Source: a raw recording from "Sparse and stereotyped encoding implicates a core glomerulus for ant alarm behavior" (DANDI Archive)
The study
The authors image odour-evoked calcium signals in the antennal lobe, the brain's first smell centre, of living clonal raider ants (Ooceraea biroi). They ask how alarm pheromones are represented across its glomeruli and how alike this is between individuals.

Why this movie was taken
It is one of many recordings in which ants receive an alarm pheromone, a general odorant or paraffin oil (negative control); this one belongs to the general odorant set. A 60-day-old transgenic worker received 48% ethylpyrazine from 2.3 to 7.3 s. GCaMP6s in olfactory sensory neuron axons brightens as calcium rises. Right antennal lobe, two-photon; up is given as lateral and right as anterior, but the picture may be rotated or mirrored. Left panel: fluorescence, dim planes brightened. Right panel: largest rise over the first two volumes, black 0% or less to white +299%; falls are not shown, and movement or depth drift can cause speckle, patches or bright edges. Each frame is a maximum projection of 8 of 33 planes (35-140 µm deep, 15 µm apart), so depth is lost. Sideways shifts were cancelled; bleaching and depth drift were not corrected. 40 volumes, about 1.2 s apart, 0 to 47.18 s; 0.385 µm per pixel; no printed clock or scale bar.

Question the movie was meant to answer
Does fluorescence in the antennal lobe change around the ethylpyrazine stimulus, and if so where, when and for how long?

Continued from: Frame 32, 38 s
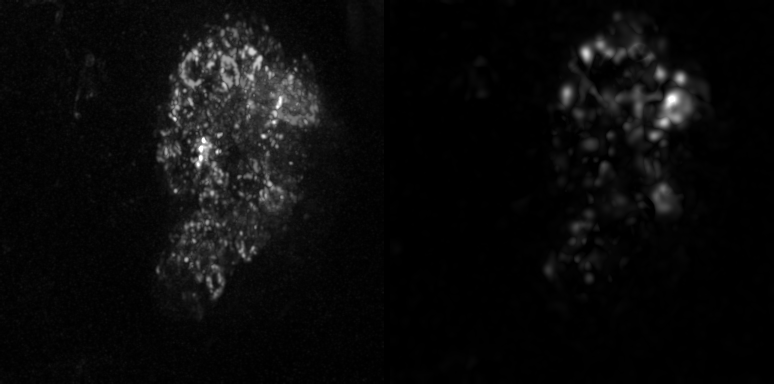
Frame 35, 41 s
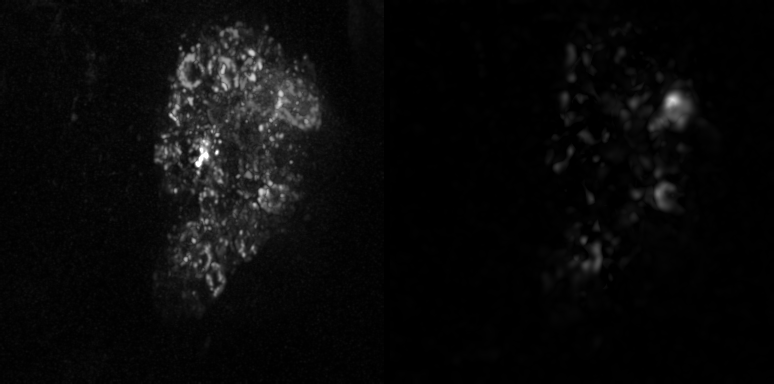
Both anterior glomeruli are losing signal by 41 s, about 34 s after ethylpyrazine nominally ended, though neither has returned to baseline. The lobe settles further at 39 s, shifts again at 40 s and recovers by 41 s, when the lateral spots and cross-like rise nearly vanish and the site medial to the bright clump goes dark again. The anterior-lateral rise stays rounded throughout but drops from almost 130% to about 100%, compared with about 180% in the similarly settled volume at 27 s. Slowing sensory firing or calcium clearance would produce such a gradual decline; bleaching could add a little, and a small depth change is possible.

The anterior-medial rise stays modest at 39 s, fades to a hollow patch at 40 s and returns as only a moderate crescent, although its axon terminals look dense again. My 38 s explanation, incomplete settling, is therefore less secure: slowing sensory firing could contribute, but a crescent also fits a shifted edge.

At 40 s the lateral pattern closely repeats 38 s while the site medial to the clump and the compact rise farther medial refill, so displacement probably differs between planes or parts of the lobe.

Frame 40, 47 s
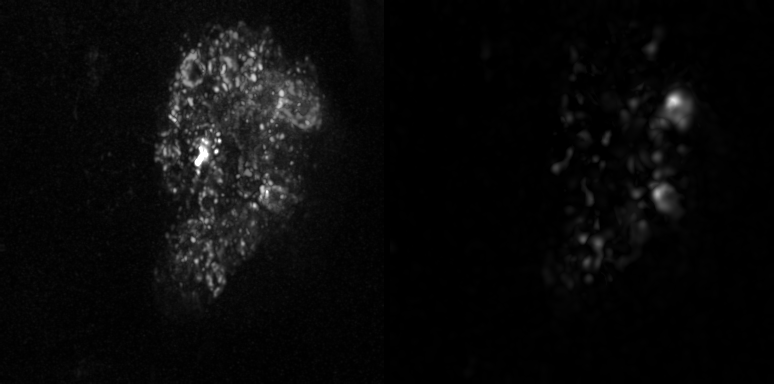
Both anterior glomeruli are still above baseline when recording ends, about 40 s after ethylpyrazine nominally stopped, but both are weaker than at their height. The anterior-lateral one averages about 110% from 42 to 47 s, a third below its 23 to 28 s level, though it still stands out. The anterior-medial one remains crescent-like during a brief shift at 42 s, then fills out and brightens to about 95% by 45 s, dims at 46 s and partly refills by 47 s; on average it is at about half its 23 to 28 s level. My 41 s suggestion that input is declining therefore survives, with small depth changes producing much of the volume-to-volume fluctuation in both.

By 47 s several lateral and medial rings have lost definition and the bright clump has narrowed, so the tissue is still not still, yet these two rises clearly exceed the scattered ones.

The movie's best answer is a localised rise in two anterior glomeruli, clear by 10 s, strongest around 23 to 28 s and only partly recovered. Lingering odour keeping receptors active is the likeliest reason it lasts, with slow calcium clearance a possible help. Movement hides its exact onset, and depth changes still limit how precisely its decline can be measured.

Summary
Olfactory sensory neurons send axons from the antenna into glomeruli, where spikes let calcium into their terminals and brighten GCaMP6s, so this signal reports the lobe's input. The lobe starts quiet at 0 s. Patches appear at about 2 s, as ethylpyrazine arrives, but resting anatomy rearranges too, so movement probably causes much of the 2-8 s signal. From 8 to 10 s, an anterior-lateral and an anterior-medial glomerulus strengthen to over 90% while most other rises fade, probably because axons of two receptor types are taking up calcium. The anterior-lateral one keeps climbing, to about 180% at 27 s; the anterior-medial one varies between about 75% and 140% until 24 s.

Displacement recurs, strongly at 25, 29 and 36 s and more weakly at 33 and 40 s, scattering rises across the lobe and disrupting its glomerular rings. As the anatomy returns, the anterior-lateral rise re-forms each time; the anterior-medial one also returns, sometimes a volume or more late. Both then weaken, averaging about 110% and 60% from 42 to 47 s: a partial recovery, with neither back at baseline.

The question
The movie answers most of it. The credible rise is confined to two anterior glomeruli, is emerging at 8 s, clear at 10 s, strongest around 23 to 28 s and still present at 47 s, about 40 s after nominal odour offset. The full duration is unknown because recording ends first.

Other trials support an odour response. In the same ant, a second ethylpyrazine trial raises both glomeruli at 8-10 s and keeps them raised to the end, whereas paraffin oil produces scattered, movement-linked rises but no sustained compact pair there. In another ant, with little movement, one anterior-lateral glomerulus starts at 7-8 s, climbs for about 25 s and stays high; a third ant's trial showed scattered rises throughout and could not be judged.

Exact onset is less certain: movement accompanies odour arrival, and the anterior-medial glomerulus shows a weak rise from 5 s. An 8-10 s start is expected here, since the laboratory uses the first five volumes as baseline and volumes 9-14 for the peak (PMC11265976). The widespread rises at 25, 29 and 36 s are not good evidence of odour input, because anatomy changes with them.

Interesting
1. The anterior-lateral glomerulus keeps gaining calcium for some 20 s after the odour nominally ends, so calcium entry probably outlasts it. Odour may linger in the delivery line or on the antenna. In flies, about a quarter of glomeruli show sensory-axon responses that outlast a 10 s odour (PMC5960692), though 40 s is long. I am fairly sure the rise is real, but unsure of its cause. Longer recordings with a photoionisation detector at the antenna, several concentrations and a calcium-insensitive reference fluorophore would separate these from drift.

2. The lobe shifts reversibly every third volume, 3.6 s, between 25 and 40 s. Haemolymph pumping, gut movement or muscle contraction could push it. It also shifts repeatedly in this ant's paraffin oil trial, so odour is not required. I am confident it moves, but not of its true rhythm, since 1.2 s sampling could alias a faster beat. Fast single-plane imaging with simultaneous body video would test this.

3. Many resting glomeruli look like beaded rings with dark cores, suggesting that sensory terminals occupy the rind and leave the core to other neurites. I am moderately sure, although projection may distort rings. Immunostaining GCaMP6s with a synaptic marker, alongside dye-filled projection neurons, could show what fills the cores.

